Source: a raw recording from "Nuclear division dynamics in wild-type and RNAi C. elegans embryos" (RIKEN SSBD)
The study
A collection of 3D time-lapse recordings of early C. elegans embryos, either wild type or with one gene silenced by RNAi, made to measure nuclear division dynamics. This copy lists four recordings for R08D7.1 RNAi and four of wild type (N2).

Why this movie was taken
It is one of the R08D7.1 RNAi recordings. It was not chosen for what it shows and may be uneventful. Imaging is label-free DIC, so there is no fluorescent marker and grey levels reflect optical relief, not a molecule. The six panels are six focal planes of the same embryo, 3.5 µm apart, in reading order; a nucleus can pass from one panel to the next. There are 180 frames, 40 s apart, from 0 to 119.3 min. Time since fertilisation is not recorded and anterior is not marked. The stated scale is 0.158 µm per pixel; frames were shrunk, and the record does not say whether this figure applies before or after. Each frame was divided by its median brightness, so overall brightness changes cannot be interpreted. 22 frames are missing and appear black. The time and method of RNAi treatment are not given.

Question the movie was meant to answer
When and where do nuclei divide in an early embryo after R08D7.1 RNAi, and does this differ from wild type?

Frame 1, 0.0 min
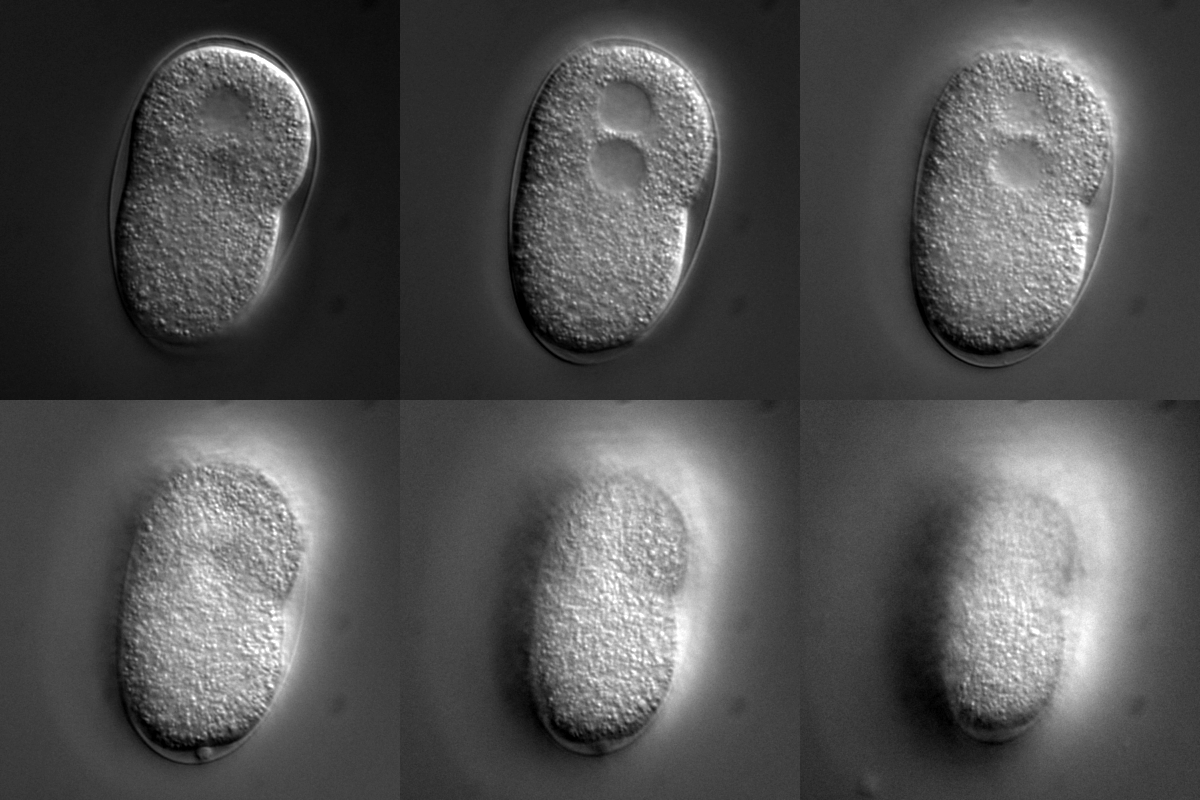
This is a one-cell C. elegans embryo inside its eggshell, caught as the maternal and paternal pronuclei come together before the first mitosis. Yolk granules and other organelles make the cytoplasm grainy in DIC and are excluded from the pronuclei, which therefore appear as two smooth discs, nearly touching, in one half of the cell. In wild type, sperm-derived centrosomes nucleate microtubules along which dynein draws the maternal pronucleus toward the paternal one in the posterior. The joined pair then centres and rotates, and PAR polarity displaces the spindle posteriorly, giving a larger AB and a smaller P1 that divide asynchronously.

By that logic, the end holding the pronuclei is probably posterior, and the inner pronucleus is probably maternal. A small round body at the opposite pole, probably a polar body, supports this. The cortex is indented near mid-length, most clearly on one side, consistent with the pseudocleavage furrow, a transient actomyosin contraction; no membrane divides the cell. Both nuclear outlines are intact, so the embryo has not yet entered mitosis.

The experiment asks whether silencing R08D7.1 alters the timing or position of nuclear divisions. So far, pronuclear formation and approach look normal, but one frame cannot establish timing or how effective the RNAi was.

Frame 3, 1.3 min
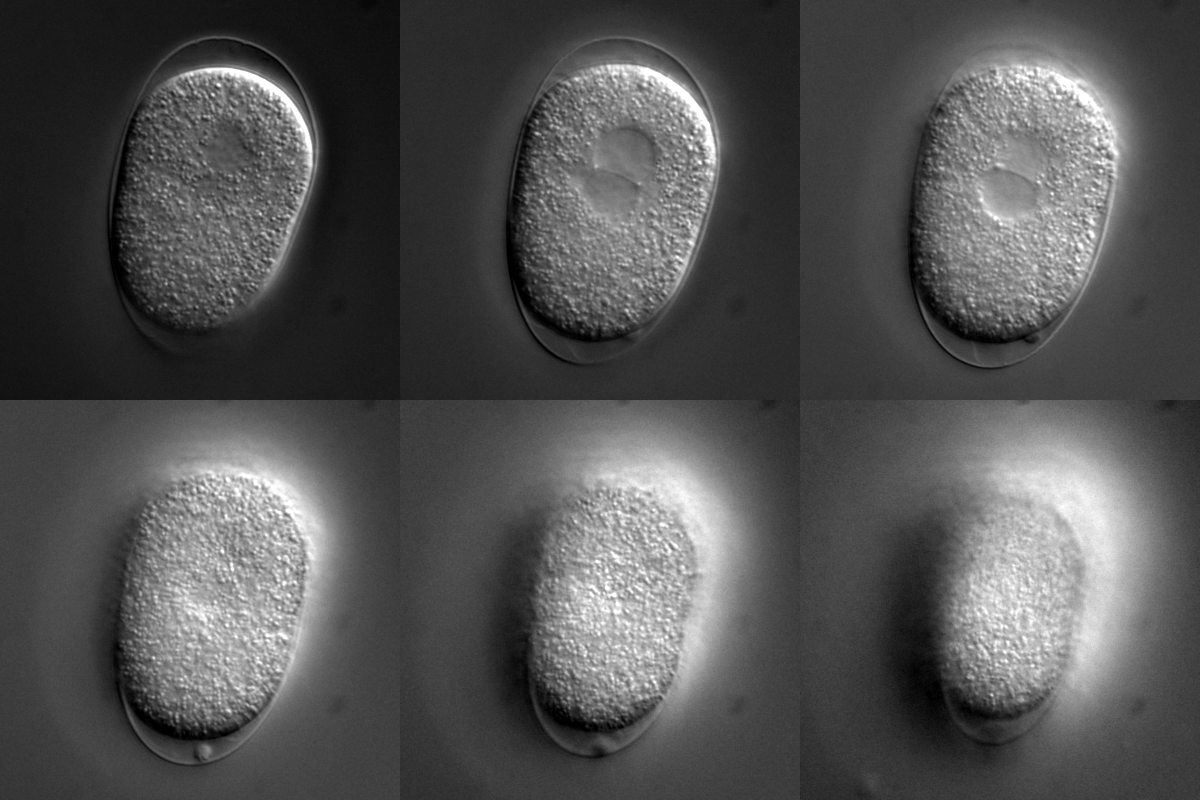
The two pronuclei have met and are now moving toward the cell centre as a pair. Their gap closed by 0.7 min, and they now press together along a flattened boundary. Both shifted inward, the outer, probably paternal one farther; the cell's own shortening accounts for only part of this, so centration has probably begun. In wild type, dynein pulling along microtubules from the paired centrosomes drives it. A granule-free patch at one edge of the junction is probably a centrosome, whose microtubules exclude yolk. The boundary tilts slightly, possibly the start of rotation, but the pair still lies roughly along the long axis.

Meanwhile the pseudocleavage furrow relaxed, mostly within 40 s, supporting its identity as a transient contraction. The cell became shorter and rounder, leaving space at both ends of the eggshell, as cortical tension probably redistributed. Both pronuclear outlines persist, so the nuclear envelopes have not visibly broken down. The sequence resembles wild type so far.

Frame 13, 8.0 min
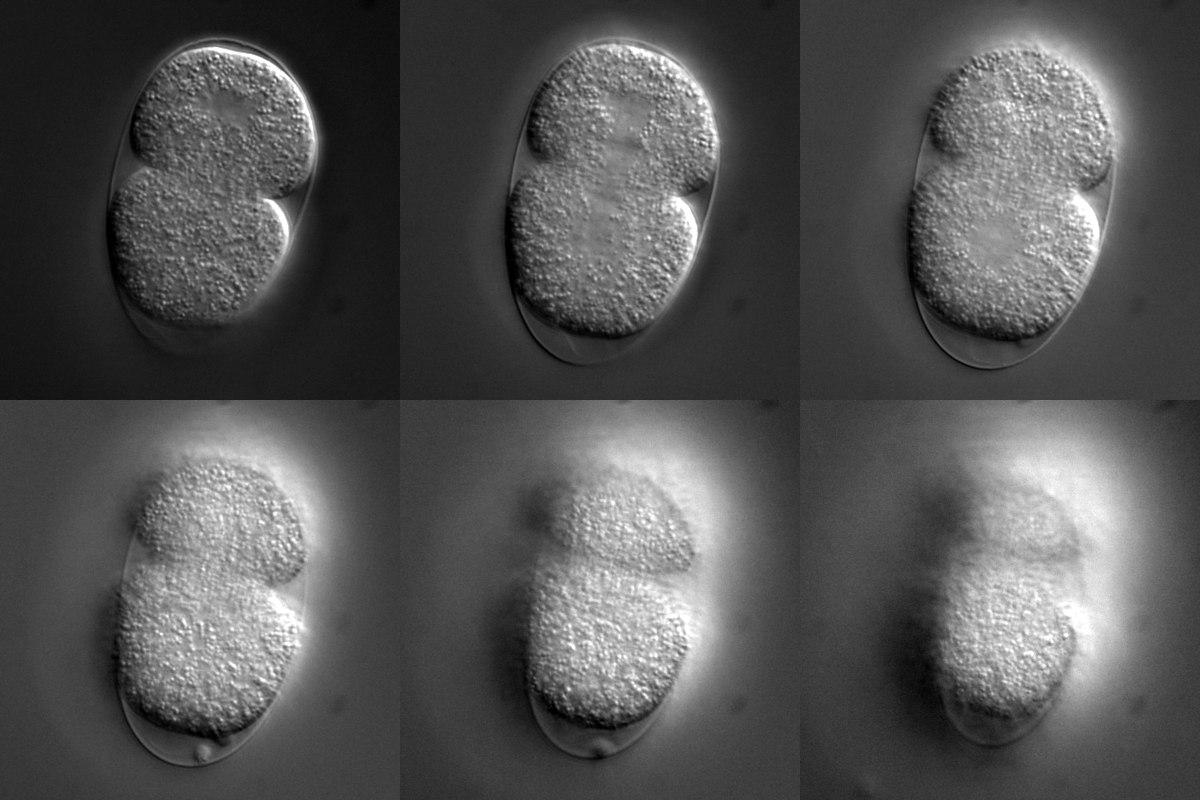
The zygote has gone through its first mitosis and is now in cytokinesis. The joined pronuclei reached the centre by 2.7 min, and by 3.3 min their boundary had turned nearly parallel to the long axis, confirming centration and rotation. This would align the centrosomes along that axis, probably through dynein pulling on astral microtubules. Both outlines were gone by 4.7 min, so the nuclear envelopes had broken down, leaving a granule-free spindle region.

The spindle region lengthened by 6.0 min, extending toward the presumed posterior, and spanned much of the cell by 6.7 min, consistent with anaphase. In wild type, stronger posterior cortical pulling (GPR-1/2, LIN-5, dynein) displaces the spindle. The cell also elongated and began to indent. Now an actomyosin furrow cuts deeply from both sides, but granular cytoplasm still joins the halves. The smaller half is at the presumed posterior, supporting it as future P1 and the other as AB. Their clear polar zones lie at different depths, so the division axis tilts. No obvious defect appears.

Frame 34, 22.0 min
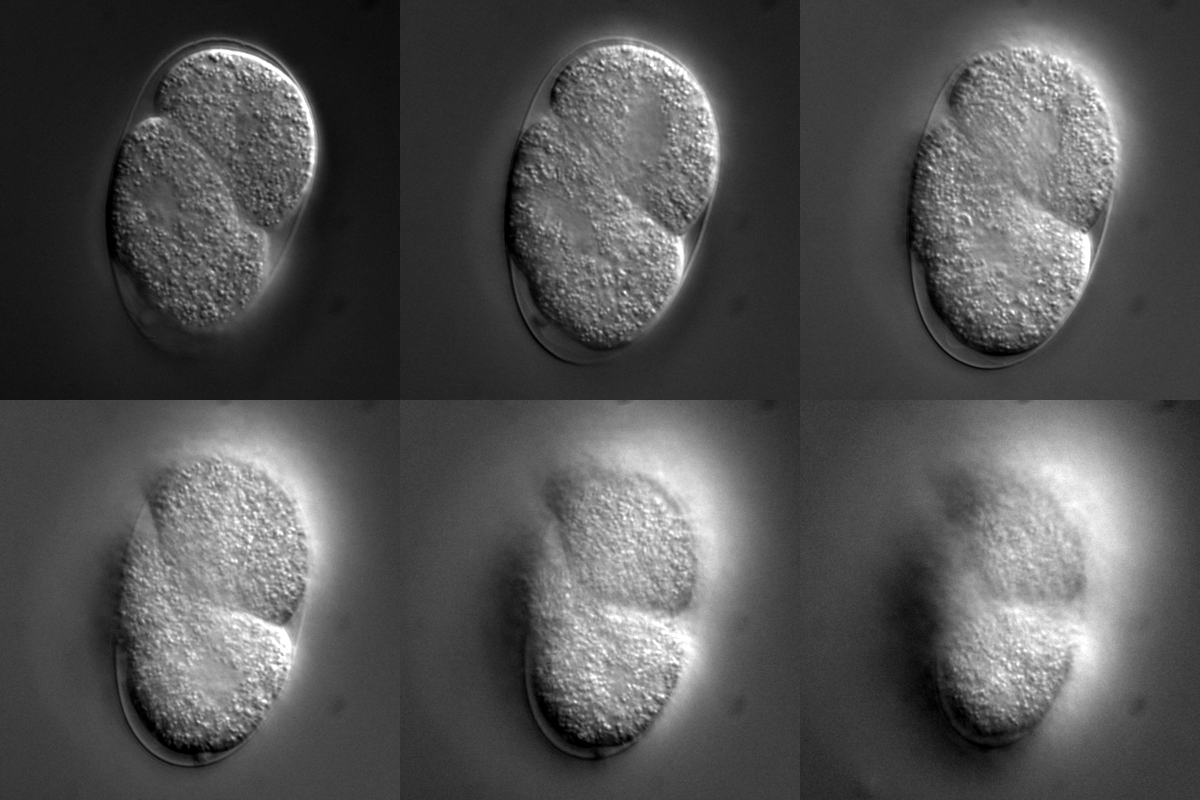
The embryo has completed its first cytokinesis, passed through interphase and begun the asynchronous second divisions. By 10.7 min a membrane separated the two blastomeres and small nuclei had reformed. They grew into large, granule-free discs by 17.3 min, probably as nuclear import expanded them during DNA replication.

By 20.0 min the larger cell had lost its round nuclear outline while the smaller cell's persisted, supporting the AB and P1 assignments. In wild type, AB leads partly because it inherits more PLK-1 and CDC-25, while the ATL-1/CHK-1 checkpoint slows P1. AB has since stretched obliquely alongside P1, with clear zones at different depths, consistent with anaphase poles. The eggshell probably forces the lengthening AB to skew, turning the shared boundary and pushing P1 aside. The AB end beside P1 would become ABp. P1's clear area is now elongated without a crisp outline, so it has probably entered mitosis too. The order and geometry resemble wild type.

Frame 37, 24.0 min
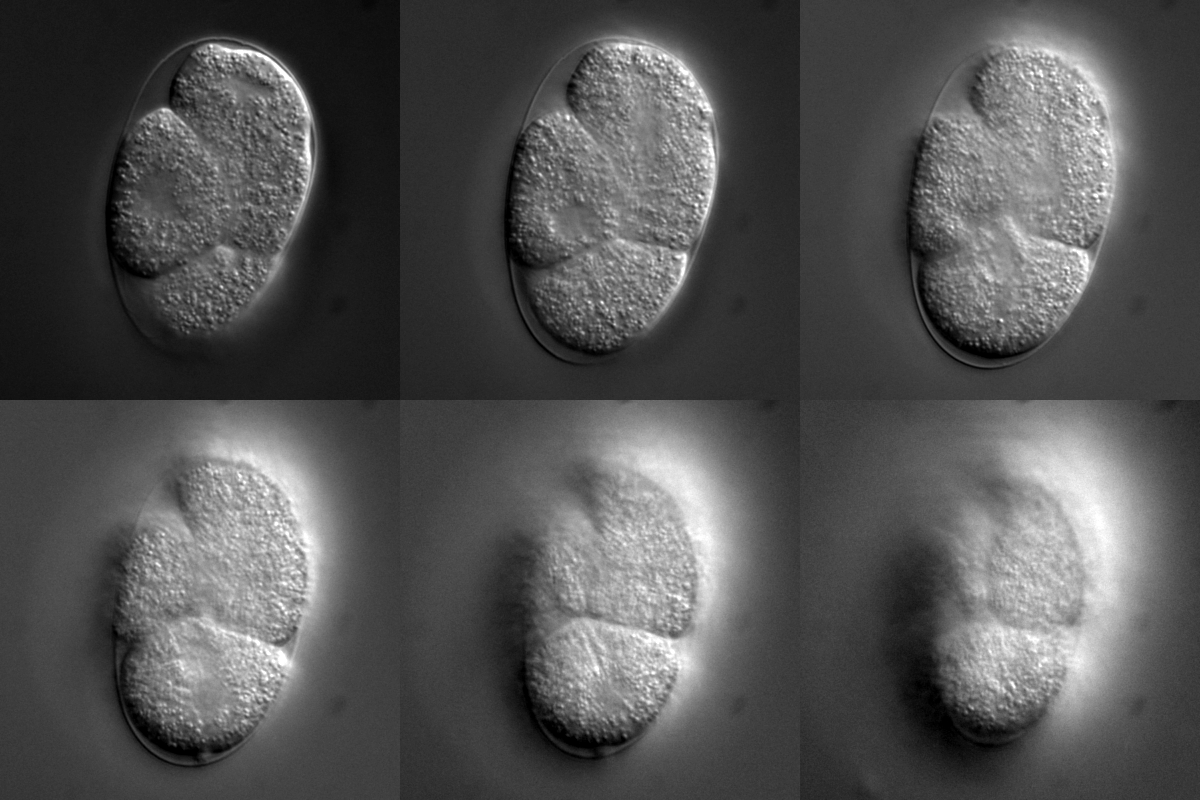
AB is now in cytokinesis while P1 follows it into what looks like anaphase. A furrow first notched AB's free side at 22.7 min, deepened by 23.3 min, and now a boundary separates its daughters in most focal planes. In one middle plane a clear channel still crosses the cleft, probably the spindle midzone with its last cytoplasmic connection. The daughter beside P1 is presumptive ABp; the one at the anterior end is ABa. ABa's streaks converging toward the cleft are probably microtubule bundles with granules aligned between them.

P1's clear zone has become a narrow streak along its long axis, and a flat clear bar has appeared near its posterior cortex, with another clear area deeper and more anterior. This fits an elongating spindle whose posterior aster is flattened, as in wild-type P1, probably under strong cortical pulling. P1 has lengthened but shows no clear furrow. Its lag behind AB is only minutes, and its axis should yield anterior EMS and posterior P2; nothing is overtly abnormal.

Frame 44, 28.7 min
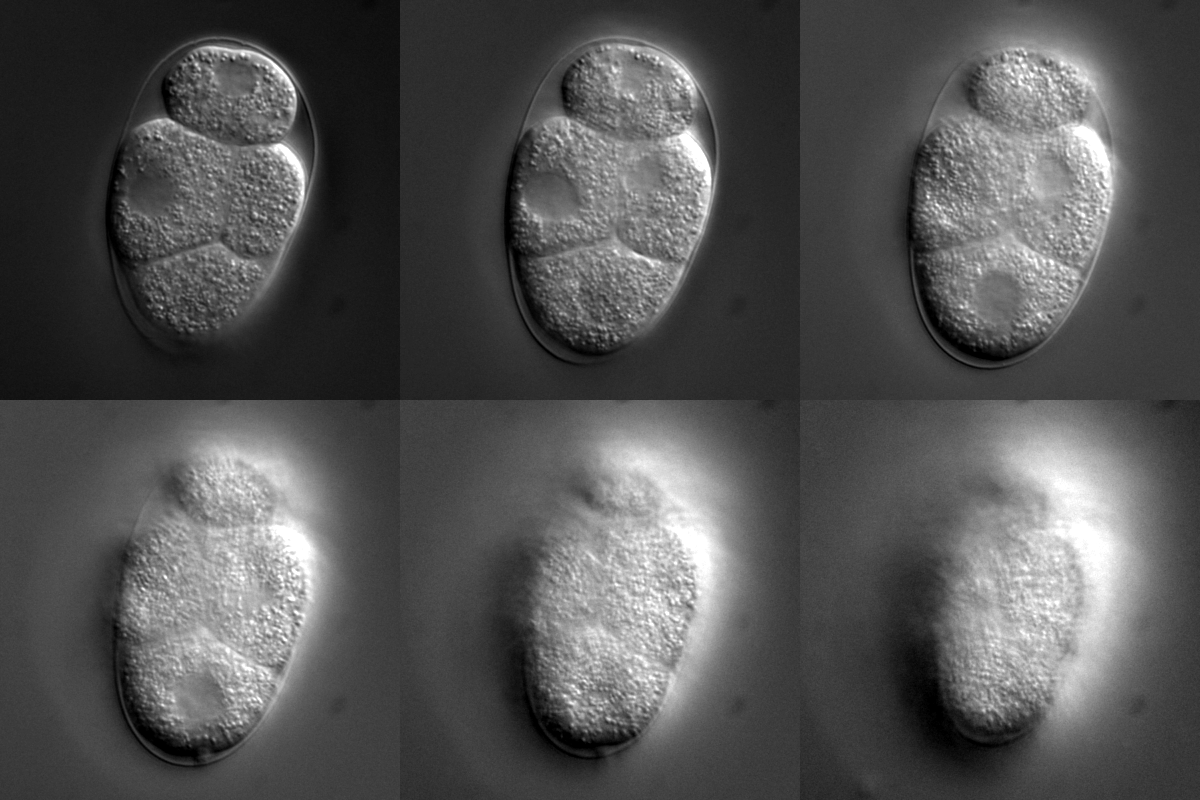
P1 has finished dividing, giving a four-cell embryo whose daughters are all back in interphase. The P1 furrow appeared at 24.7 min, about two minutes after AB's, and by 25.3 min it had separated a smaller posterior cell, P2, from EMS. The unequal split fits a posteriorly displaced spindle. P2's clear zone was still flattened at 26.7 min, probably under its aster, but has since rounded into a nucleus.

AB's last clear channel is no longer evident, so ABa and ABp have probably sealed apart. All four cells now contain rounded, granule-free nuclei that grew quickly, probably through nuclear import. ABp's nucleus has moved from beside ABa toward its free surface, and EMS's also lies nearer its outer side, probably carried by microtubules.

The cells settle into the wild-type rhombus, with P2 touching ABp and EMS but not ABa. In wild type, that contact lets P2 signal to ABp through Notch and to EMS through Wnt; neither signal is visible here. Division order and geometry still look normal.

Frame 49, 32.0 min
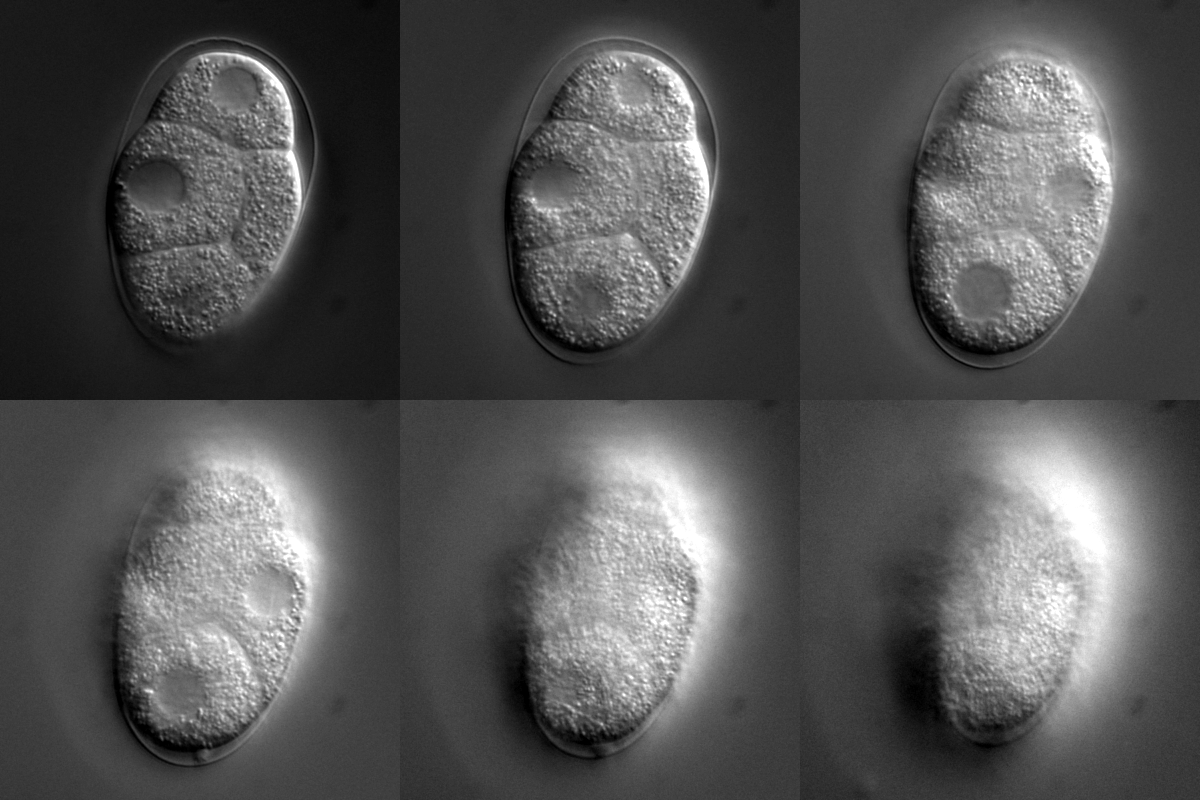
The four cells are in interphase, preparing for the next divisions: each still has an intact nucleus, and these have become rounder and sharper. Growth is clearest in ABa, whose nucleus now reaches into a neighbouring focal plane, and in P2. This fits continued nuclear import and probably DNA replication, with no cell yet visibly in mitosis.

Meanwhile the cells have settled more tightly together. P2 was a separate oval with deep notches beside it; by 30.7 min much of the gap had closed, and P2 is now a dome seated broadly on EMS and ABp. Cortical tension has probably fallen after cytokinesis, letting adhesion, through HMR-1/E-cadherin and SAX-7 in wild type, widen the contacts. One of the middle cells also spreads along ABa's flank while its nucleus shifts deeper, so the rhombus is adjusting in three dimensions, probably under eggshell confinement. Both middle-cell nuclei stay near their outer surfaces. No abnormality is evident.

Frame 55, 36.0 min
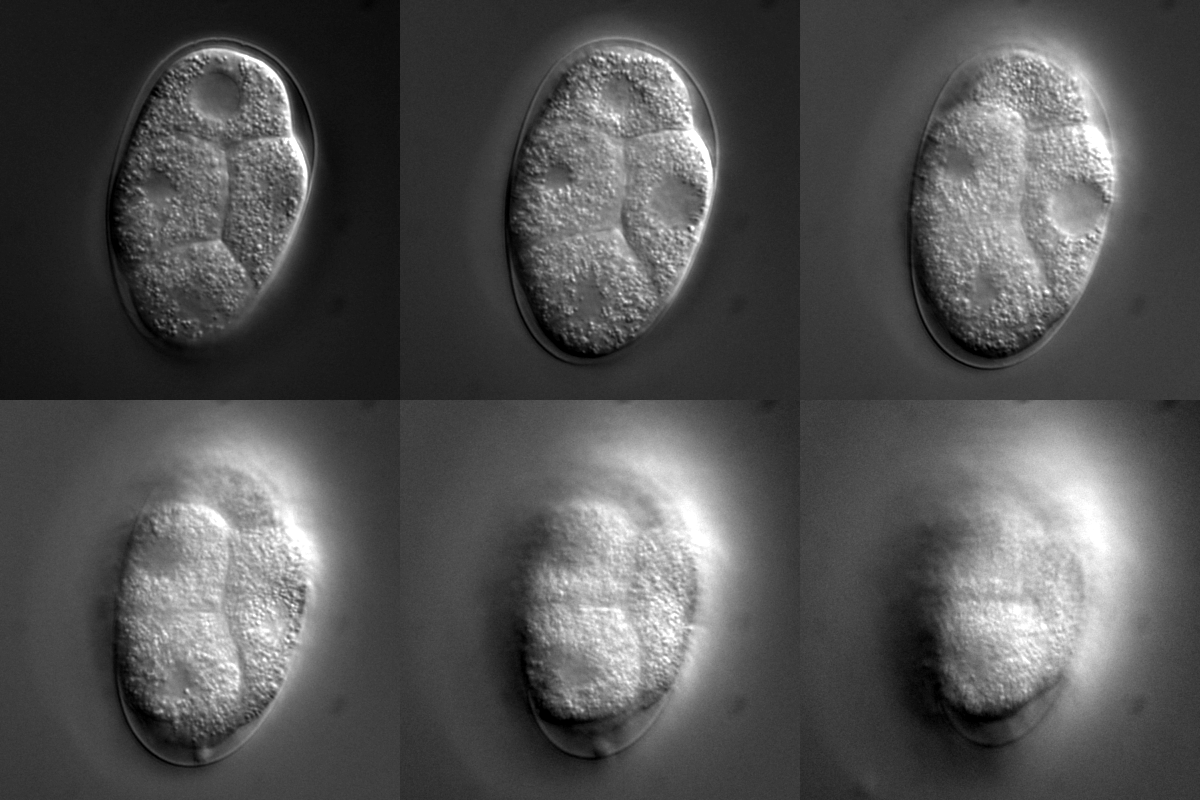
The two anterior blastomeres, ABa and ABp, have entered mitosis nearly together while EMS and P2 remain in interphase. ABa's nuclear outline blurs by 34.0 min; ABp's nucleus shifts inward and loses its crisp edge by 34.7 min, so both nuclear envelopes have probably broken down. This synchrony identifies the middle cell opposite EMS as ABp. EMS and P2 still have large, sharp nuclei, fitting the wild-type lag of the P1 lineage.

After 34.7 min change is rapid. Both AB cells now hold only small clear patches, probably spindle poles or parts of spindles, at several depths in ABp. Both bulge farther into the deeper planes, where a boundary now separates them. This suggests spindles oriented largely through the depth of the embryo and anaphase lengthening, consistent with the wild-type left–right division, although no furrow is visible. EMS's nucleus moves to shallower planes, probably as the lengthening AB cells displace it within the eggshell. Nothing is clearly abnormal.

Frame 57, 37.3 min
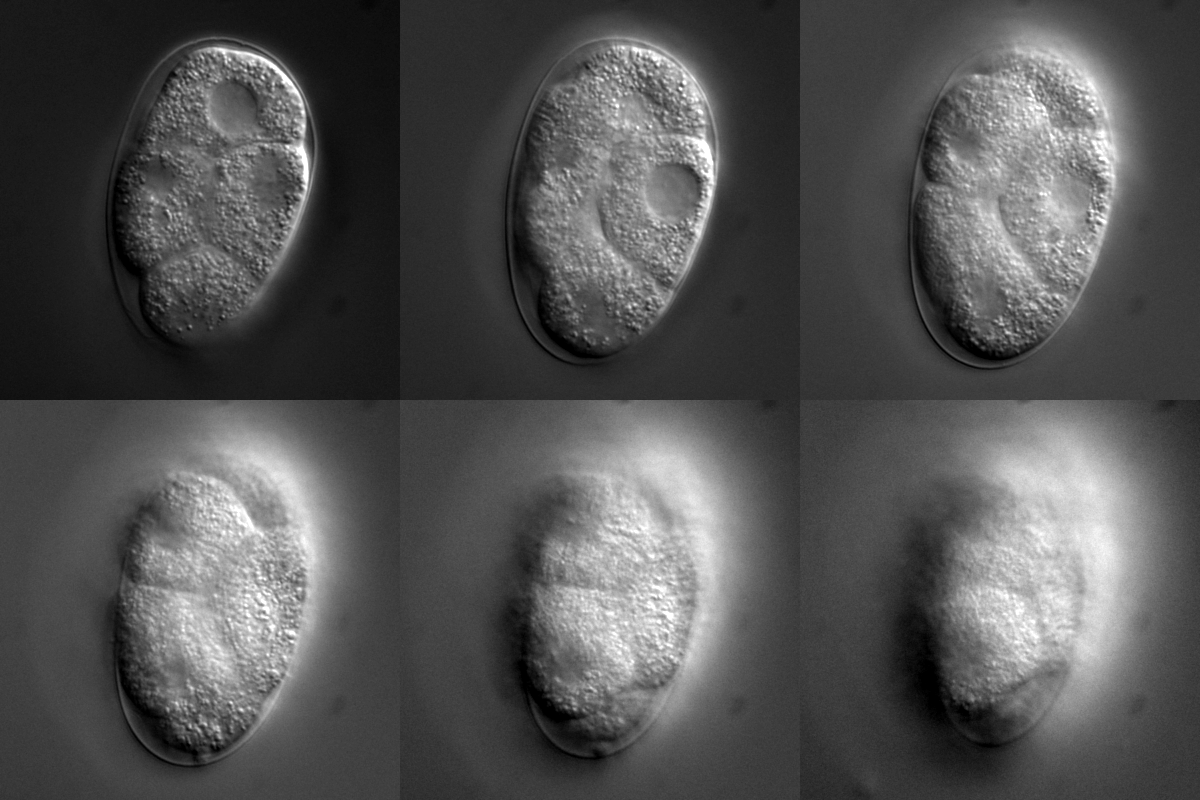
ABa and ABp are carrying their depth-directed divisions through late anaphase, probably into early cytokinesis, and both are skewing the same way. Their mutual boundary shifts toward the anterior in the shallow planes but toward the posterior in the deeper ones, so the shallow halves advance anteriorly as the deep halves retreat. In wild type, this chiral skew, driven by actomyosin cortical flows, sets left–right asymmetry, with left daughters lying more anterior. The handedness would fit wild type if the shallow planes face the left side, but the focus direction is not recorded.

Sharp notches now indent the free surface beside ABp. Most formed after 36.7 min; some mark the shifting ABa–ABp contact, others may be new furrows, but no complete daughter boundary is clear.

EMS and P2 keep large, crisp nuclei, so their mitotic delay persists. EMS's nucleus moves shallower again and P2 spreads into the posterior eggshell space, probably as the skewing AB cells squeeze them. Nothing looks overtly abnormal.

